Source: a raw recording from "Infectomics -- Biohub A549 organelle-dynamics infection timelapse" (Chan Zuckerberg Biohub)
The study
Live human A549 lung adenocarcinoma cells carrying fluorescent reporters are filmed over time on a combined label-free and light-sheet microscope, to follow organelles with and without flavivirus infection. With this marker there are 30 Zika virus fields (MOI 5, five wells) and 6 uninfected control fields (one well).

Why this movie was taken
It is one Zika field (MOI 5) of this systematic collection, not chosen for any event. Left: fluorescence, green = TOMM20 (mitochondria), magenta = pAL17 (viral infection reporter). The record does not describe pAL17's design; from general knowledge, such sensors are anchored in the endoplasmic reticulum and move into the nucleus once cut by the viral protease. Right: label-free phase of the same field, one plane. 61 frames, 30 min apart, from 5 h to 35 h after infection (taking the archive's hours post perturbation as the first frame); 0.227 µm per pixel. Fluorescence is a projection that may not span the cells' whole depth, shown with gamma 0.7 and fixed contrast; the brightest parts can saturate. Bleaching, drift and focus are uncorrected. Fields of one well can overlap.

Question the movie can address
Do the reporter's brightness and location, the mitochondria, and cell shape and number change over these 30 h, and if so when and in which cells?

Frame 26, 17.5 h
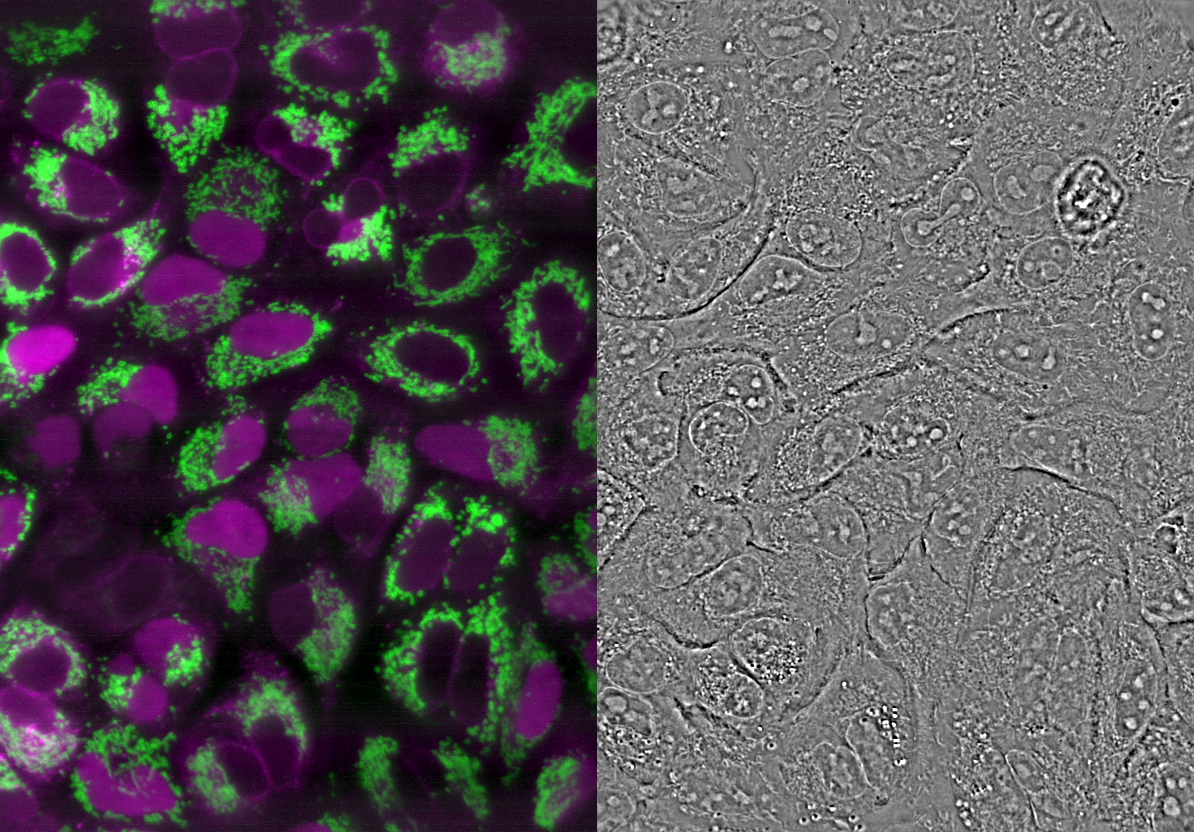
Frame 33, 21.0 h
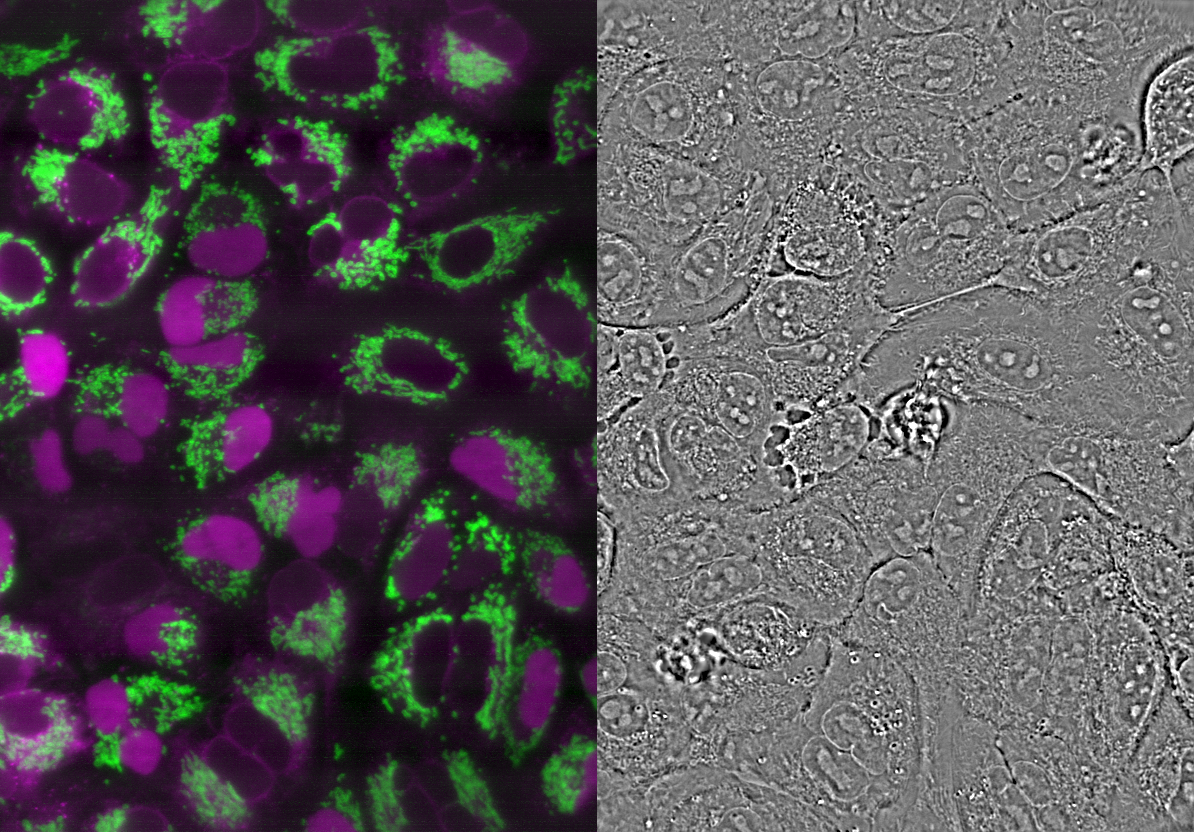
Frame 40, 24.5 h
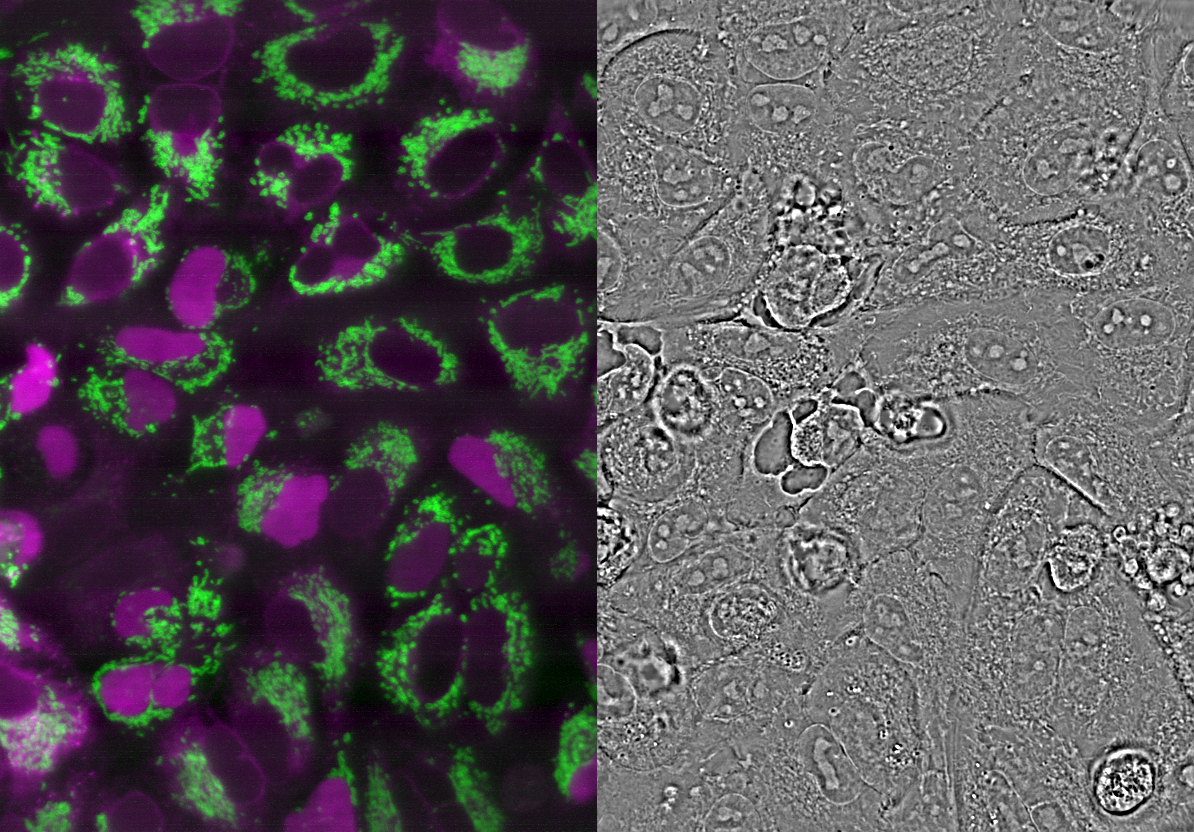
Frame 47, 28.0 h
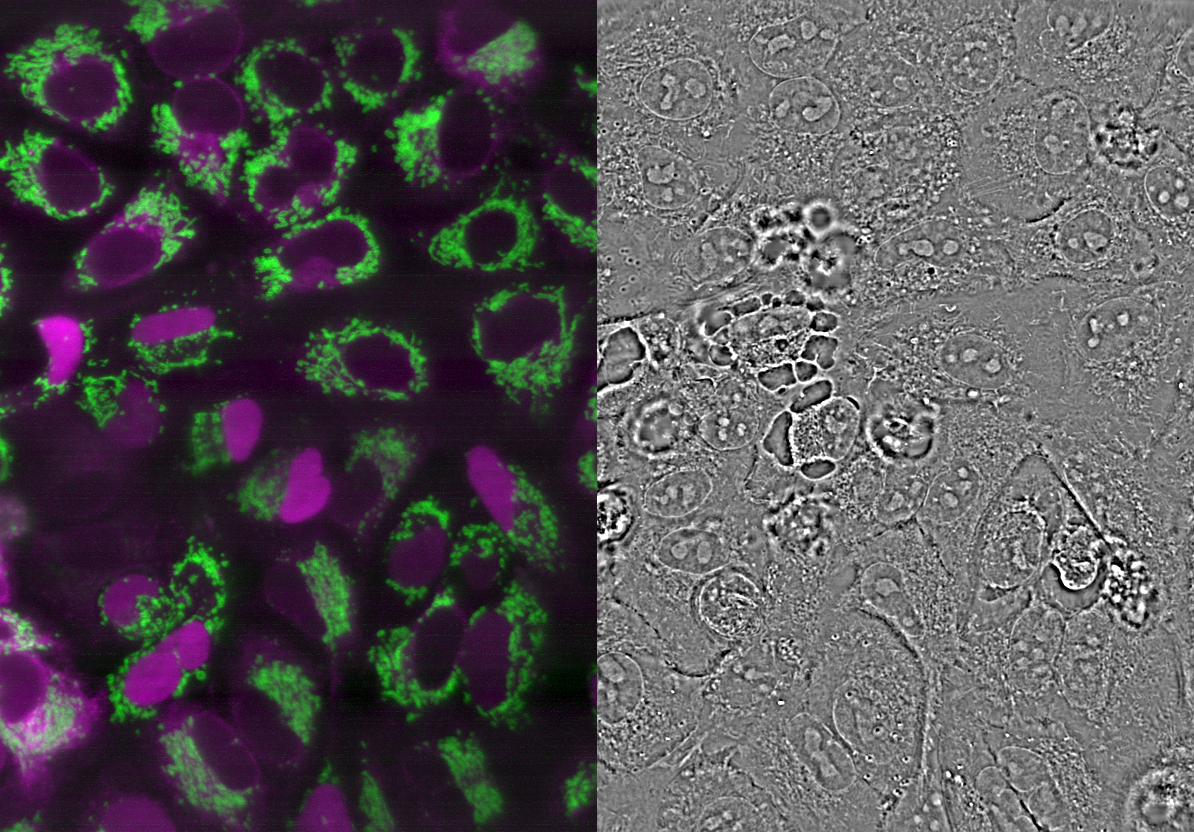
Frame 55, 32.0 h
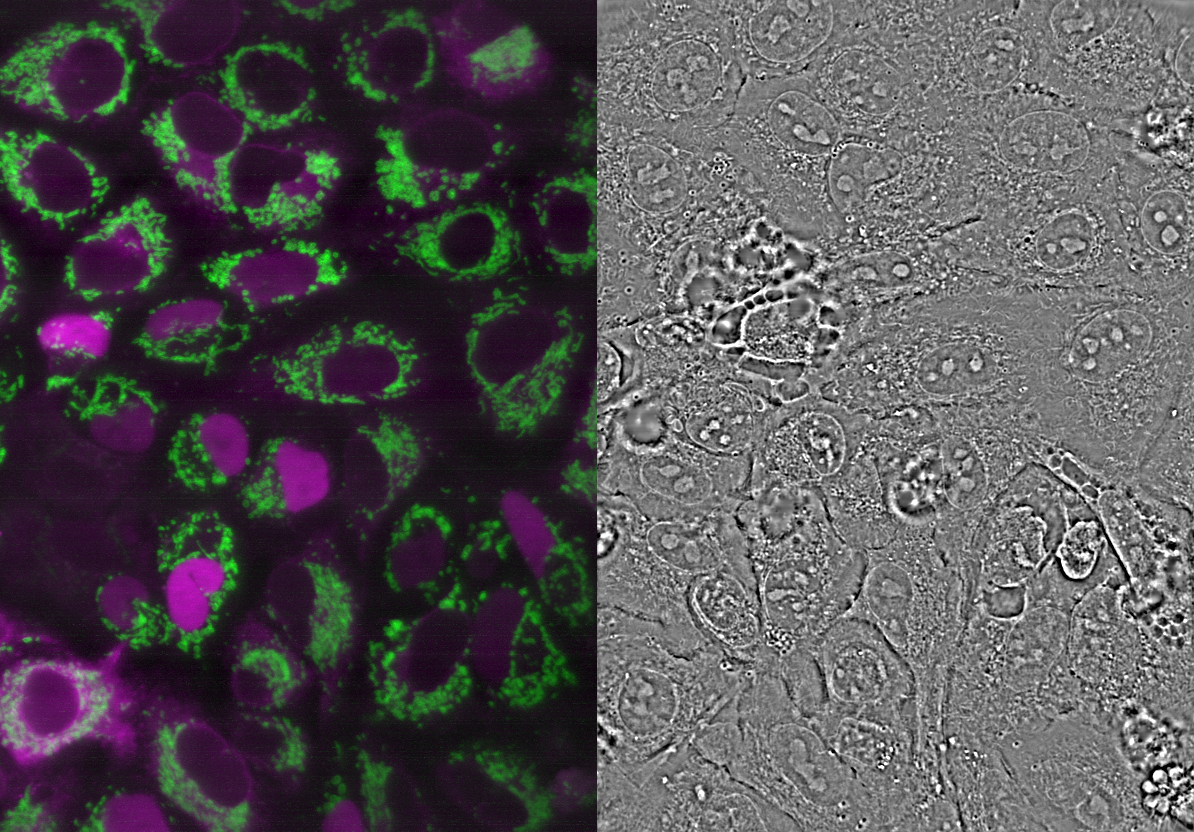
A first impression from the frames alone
Nuclear lobulation in the dim sisters is reversible and recurs without a new mitosis. The sister nuclei become dumbbell-shaped and multilobed from 17 h. The dumbbell rounds out by about 29.5 to 30.5 h. The other becomes kidney- or crescent-shaped (27 to 31.5 h), looks like one oval at 34.0 h, then shows several bubble-like lobes outlined by pAL17 at 35.0 h, with no rounding seen in the frames shown. I attributed the lobes to faulty nuclear reassembly; a single assembly error does not easily explain recurrence 21 h after division. A pAL17 and mitochondrial cluster in the notch suggests continuing pulling or pressing from the centrosome or Golgi region on a soft nucleus. Faulty assembly could still have created the weak lamina.

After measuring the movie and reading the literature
A cancer-cell nucleus smooths, then lobes again
One lung cancer cell's nucleus went from lobed to smooth and back to lobed without dividing, while its sister only smoothed; their mother was lobed before dividing, and uninfected cells show related changes, so this is neither a one-off division error nor a virus effect alone.

What could not be tested comes first. There is no 3D stack, no lamin, centrosome or Golgi marker and no perturbation, so the cause of lobing is untested, and I did not count whether infection changes its frequency.

The observation itself is there. Reading every frame, the upper sister goes from a bean to three lobes (19.5-23.5 h), to a crescent, to a compact smooth outline (33.5 h), and within 1-1.5 h is three-lobed again. The lower sister is a dumbbell from 17 to 27 h and then straightens; it does not lobe again. So smoothing is seen in three of three nuclei of the family, but recurrence in one of three. Where the contour fits, the upper nucleus's solidity runs 0.90, 0.72, 0.96, 0.84; a smooth neighbour gives 0.95-0.97. About half of the contours failed, and an earlier watershed missed the final clefts altogether.

The first reader missed that the mother was already a dumbbell at 5-7.5 h, then a kidney, and became compact by about 12.5 h, before mitosis. Lobing therefore came before the 14 h division, and an error in that division cannot be its only cause; an earlier one might.

Zika is not needed. In uninfected A_2_0002 two of two daughters of one cell are simple at first and clefted 2-3 h after division. In uninfected A_2_0006 one shallow cleft comes, fades and returns. But reversibility is not general: a multilobed neighbour in A_2_0002 stayed lobed until its mitosis, daughters in B_2_0006 kept their small lobes, and two daughters of another lobed A_2_0002 cell did not become multilobed, which speaks against inheritance.

The centrosome or Golgi idea is half supported at best. The mother, the lower sister late on, and one B_2_0006 cell have the notch at the bright reporter patch. The lower sister at first, the upper sister at 17-18.5 h and at 35 h, and both uninfected examples have clefts on the opposite side.

Could the projection make this? It may not span the cell's depth, so tilt can produce single-frame jumps such as the lower sister at 16-16.5 h. Gradual straightening over hours and the sharply rimmed final lobes are harder to explain that way, but only 3D data would settle it.

The record has no paper. The nearest paper that I opened, PMC4350100, ties lobing to faulty reassembly after division in knockdown cells; what remains here is interphase change in unperturbed or infected A549 nuclei, with one clear recurrence. Soft, foldable nuclei are known (PMC12174318), so I rate this a modest new case.

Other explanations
1. Lobes fixed at a faulty nuclear reassembly. Against: the mother was lobed before this division and A smoothed then re-lobed. For: in uninfected A_2_0002 the right-hand multilobed nucleus stayed lobed from frame 1 to 58 until mitosis, and in B_2_0006 daughters of a division near frame 19 kept separate small lobes to frame 58. An earlier division error cannot be excluded for the mother. As sole cause here about 10%; as contributor plausible.
2. Fixed lobes that tilt or leave the imaged depth. Single-frame jumps (B f23-24, a blurred second lobe) look like this. B's gradual straightening and A's sharp rim argue against, but no 3D test. About 15%.
3. Infection causes it: present in uninfected wells; about 5% as cause, effect on frequency untested.
4. Overlapping neighbour or missed division at 35 h: excluded for A by frames 57-61.
5. Nuclear growth: fitted areas rise from about 90-110 to 140-155 square micrometres; may explain smoothing in A and B, not A's re-lobing at similar area (143 at f58, 141 at f61).
6. Reporter entry rounds B: straightening (f45-50) precedes brightening (f53); one cell.

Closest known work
Nearest opened: PMC4350100 (passages): YB-1 knockdown HeLa nuclei are lobed through faulty telophase reassembly, and not lobed if arrested in G1. Same shape; differs in needing division and knockdown. Left as new: unperturbed A549 nuclei changing lobes within interphase, with one full smooth-to-lobed recurrence.
PMC12174318 (opened, passages): nuclear envelope invaginations in mouse fibroblasts altered by microtubule drugs, with lamin A/C protective; deformable nuclei, no reversible lobing in the passages read.
PMC12863304 (opened, passages): interphase nuclear deformation under paclitaxel via SUN2 and lamin A/C; drug-driven.
PMC8699624 (opened, no match for my words): Zika viroplasm and MTOCs.
PMC10497821 (abstract only): reversible nuclear infolding in mouse neurons; nearest for reversibility.
PMC516025, PMC7699803 (abstracts only): lobed granulocyte nuclei, with conflicting cytoskeletal dependence.

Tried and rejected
Watershed contours smoothed over narrow clefts (A f60-61 scored 0.90-0.92 though clearly lobed; with them A's re-lobing would not show), so dropped. Threshold contours fit in about half the frames. Automatic tracking drifted to other objects. Hand-seeded control contours fit in roughly half of frames; most of the A_2_0002 cell's fits were partial, so its cleft changes rest on the eye, not on numbers. Lobed fractions per field were not counted. Heritability was withdrawn on the count above.

